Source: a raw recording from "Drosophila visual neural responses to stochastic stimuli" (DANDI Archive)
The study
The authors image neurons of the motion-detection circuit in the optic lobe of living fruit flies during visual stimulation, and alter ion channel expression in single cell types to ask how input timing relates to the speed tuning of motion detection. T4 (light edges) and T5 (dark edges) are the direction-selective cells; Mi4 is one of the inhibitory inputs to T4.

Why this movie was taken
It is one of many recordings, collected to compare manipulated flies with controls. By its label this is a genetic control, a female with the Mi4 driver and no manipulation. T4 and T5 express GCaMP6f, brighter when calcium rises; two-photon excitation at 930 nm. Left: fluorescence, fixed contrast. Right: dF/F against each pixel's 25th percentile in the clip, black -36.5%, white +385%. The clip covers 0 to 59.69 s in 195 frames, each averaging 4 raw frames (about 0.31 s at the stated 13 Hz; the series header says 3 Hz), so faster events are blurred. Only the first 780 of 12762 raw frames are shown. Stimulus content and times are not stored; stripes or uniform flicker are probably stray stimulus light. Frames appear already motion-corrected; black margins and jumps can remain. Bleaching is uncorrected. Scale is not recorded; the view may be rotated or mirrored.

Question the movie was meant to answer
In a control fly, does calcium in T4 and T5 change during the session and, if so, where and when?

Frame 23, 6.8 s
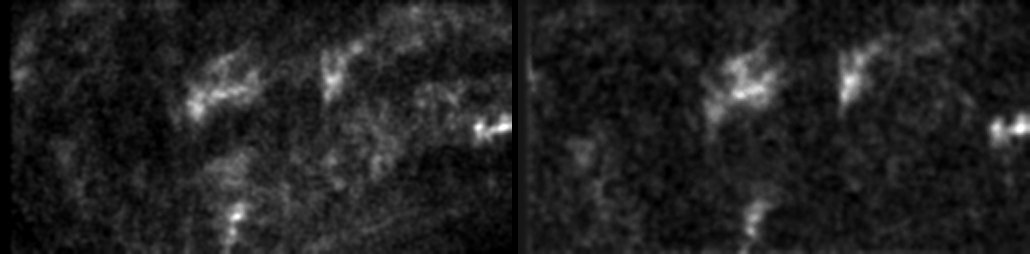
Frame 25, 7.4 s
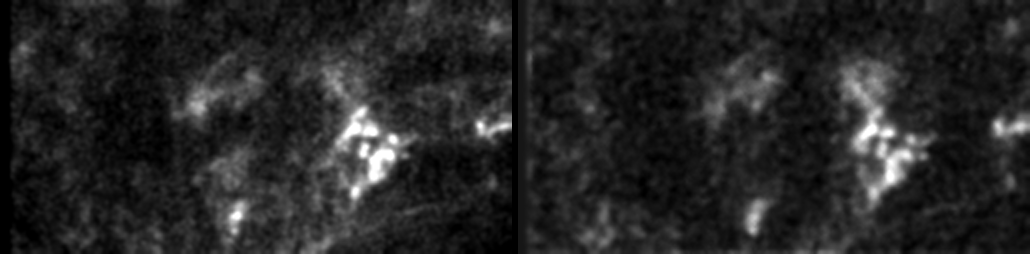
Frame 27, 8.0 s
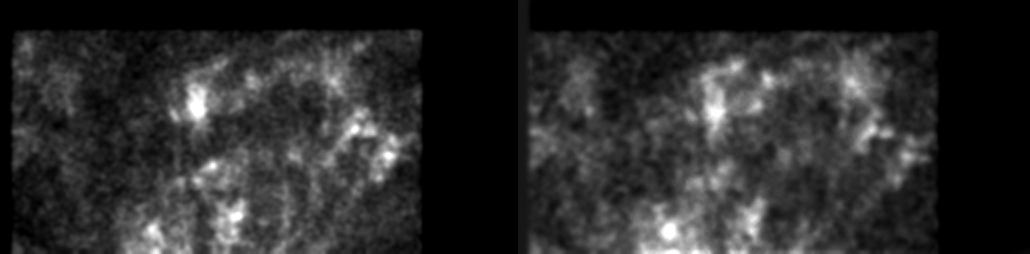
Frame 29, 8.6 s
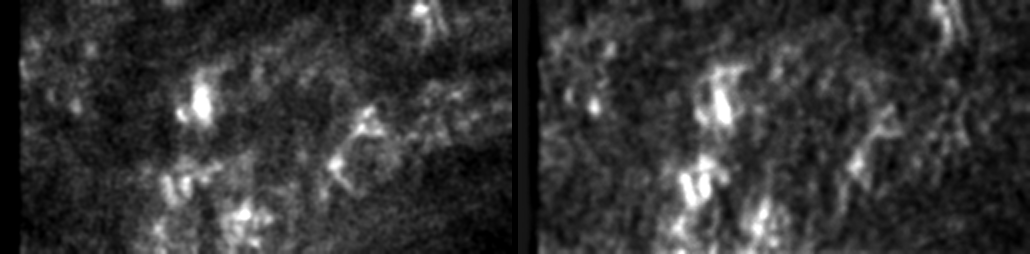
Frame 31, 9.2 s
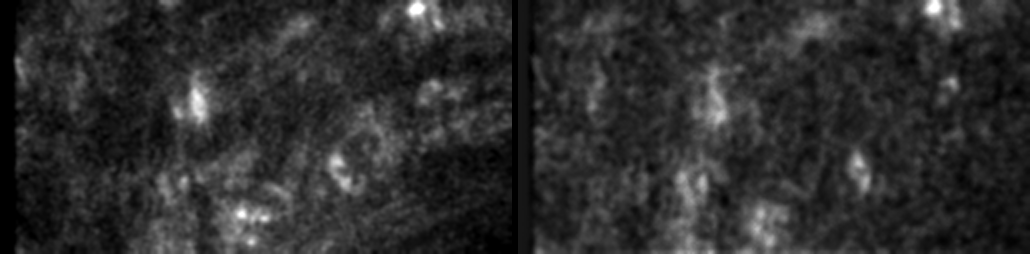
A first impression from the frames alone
An outer-to-inner order of T4/T5 activation appears three times, about 24.3 s apart. Seen: the outer end of the lower band is active at 6.8 s, followed by the inner-end arbor at 7.1-7.4 s. Bead rows at the same outer end flare at 30.8 s, followed by the inner-end chain at 31.1-32.0 s. The outer end is active again at 54.5-55.4 s, followed by the small lower-band arbor at 56.0-56.6 s. The notes report recurring sites, but not that the order of sites also repeats over three cycles, just before each light step. The bead shapes and exact positions differ between cycles, so the same region is recruited but not demonstrably the same neurites. Inference: a repeated moving or fixed-seed stimulus crosses the retinotopic map in one direction, and different neighbouring cells respond on each pass. Spontaneous activity would not easily keep both the order and the interval.

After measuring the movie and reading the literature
Repeating activity order in fly motion cells
In one fly's motion-detecting cells, activity began at one end of the imaged band and then appeared further in on three passes about 24 seconds apart, matching a screen light cycle seen in five other flies, but there the direction tended to reverse, so a stimulus that always moves one way is not shown.

The deciding test, alignment to stimulus logs over the full recording, could not be run, and the source paper could not be opened. What follows rests on 60 s from each of six flies.

T4 and T5 cells report moving light and dark edges, and their terminals map visual space, so a border drifting over the screen should light them one place after another. The first reader saw an outer-to-inner order three times, 24.3 s apart, and inferred a repeated stimulus crossing the map in one direction.

The order is there on 3 of 3 named passes. The outer end rises at 6.8, 30.8 and 55.1 s and the inner chain 0.3, 0.3 and 1.2 s later. Four of 8 outer events lead to the chain, against 1.01 expected from shifted times (P 0.010). A template of the first pass matches best 24.31 s later, and reversing or shuffling its frames does worse. The third pass matches the second well but the first only weakly.

It is not a clean wave. Half of the outer events have no sequel. Order over the whole band is not significant in two of three cycles. One burst at 53.5 s runs outward, an upper inner site leads in the first cycle, and 35-40 s shows the opposite order. Two of the delays are a single averaged frame. Averaging cannot create the 24 s spacing, but the excerpt allows only three cycles.

The link to the stimulus is inferred. All six movies share one background light cycle. In two other control flies, bright fronts sweep the band, the same way twice and then backward twice, although one of the eight sweeps fits position poorly (R 0.35). Moving light and dark edges are the likely cause; another laboratory opens T4/T5 sessions that way (PMC13211874). Whether the background is stray light is unsettled, since it looks additive in one of the two movies tested.

The one-direction claim fails for the other flies. In identical windows, the order 24 s later is closer to reversed in 5 of 5, clearly in four, and none repeats it forward. The main fly stays forward. It may have seen another sequence, been imaged along another axis, or have fixed response delays; none was tested. Its outer events precede the light rise in 2 of 3 cycles.

I judge this an ordinary stimulus-driven response, with a lack of reversal in one fly left unexplained.

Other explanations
Site-dependent delay or responsiveness to a light transition, not a moving border: about 15%. For: no continuous front in main and no reversal. Against: outer onset is 0.9 and 1.2 s before the 10% background rise in cycles 2 and 3 (but 0 s in cycle 1: both 6.8 s); fronts exist in other flies.
Spontaneous events in order by chance: about 8%. For: three cycles, half the outer events have no sequel, and sites were chosen after the first reader. Against: shift null P 0.010; matches at one and two cycles.
Repeated fixed-seed stochastic stimulus: about 7%. For: it would keep the same order in main. Against: single fronts with slow light phases in other flies.
Motion, stray light or processing artefact: under 3% for the local events. They are beads and arbors visible in the fluorescence panel as well as dF/F; the strongly shifted frames are only 27-28.
Excerpting and averaging: averaging blurs delays to about one frame but cannot make a 24 s order; the 60 s excerpt limits the count to three.

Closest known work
Nearest: PMC13211874 (opened). T4/T5 recordings always began with ON and OFF edges moving in four directions, used to select ROIs. Same cells and indicator; different lab; passages read do not report the order across the map. Left as new: only this per-fly order and its lack of reversal, in one movie.
PMC10522332 (opened): two-photon at 930 nm and 6-13 Hz; T4/T5 ROIs classed by light vs dark edges; gratings tested; no sweep order.
PMC5047565 (opened): T4/T5 terminals form topographic maps of motion direction; static maps, no temporal order.
PMC5582866 (abstract only): directional tuning of T4 ON and T5 OFF cells; no sweep order.

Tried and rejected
A clean whole-band wave in main: rank order not significant in 2 of 3 cycles; regression R 0.33-0.54, while the same measure reached 0.97 in rec_15982847. Forward repeat at 24.3 s in other flies: 0 of 5. Window mismatch (8.0 s for main, 11.4 s for others) as the reason for the difference: rerun in identical windows; main still forward. Unfiltered lag correlation: set aside, since light steps alone can give a 24 s peak. Corrected from my first version: the statement that all ordered events precede the light rise (true in 2 of 3), the statement that frames 177-179 are quiet (frame 178 shows the outer end; 182 is dim), and the statement that only cycles 1 and 2 match strongly (2 to 3 also does). Ten literature searches found no report of the sweep order.

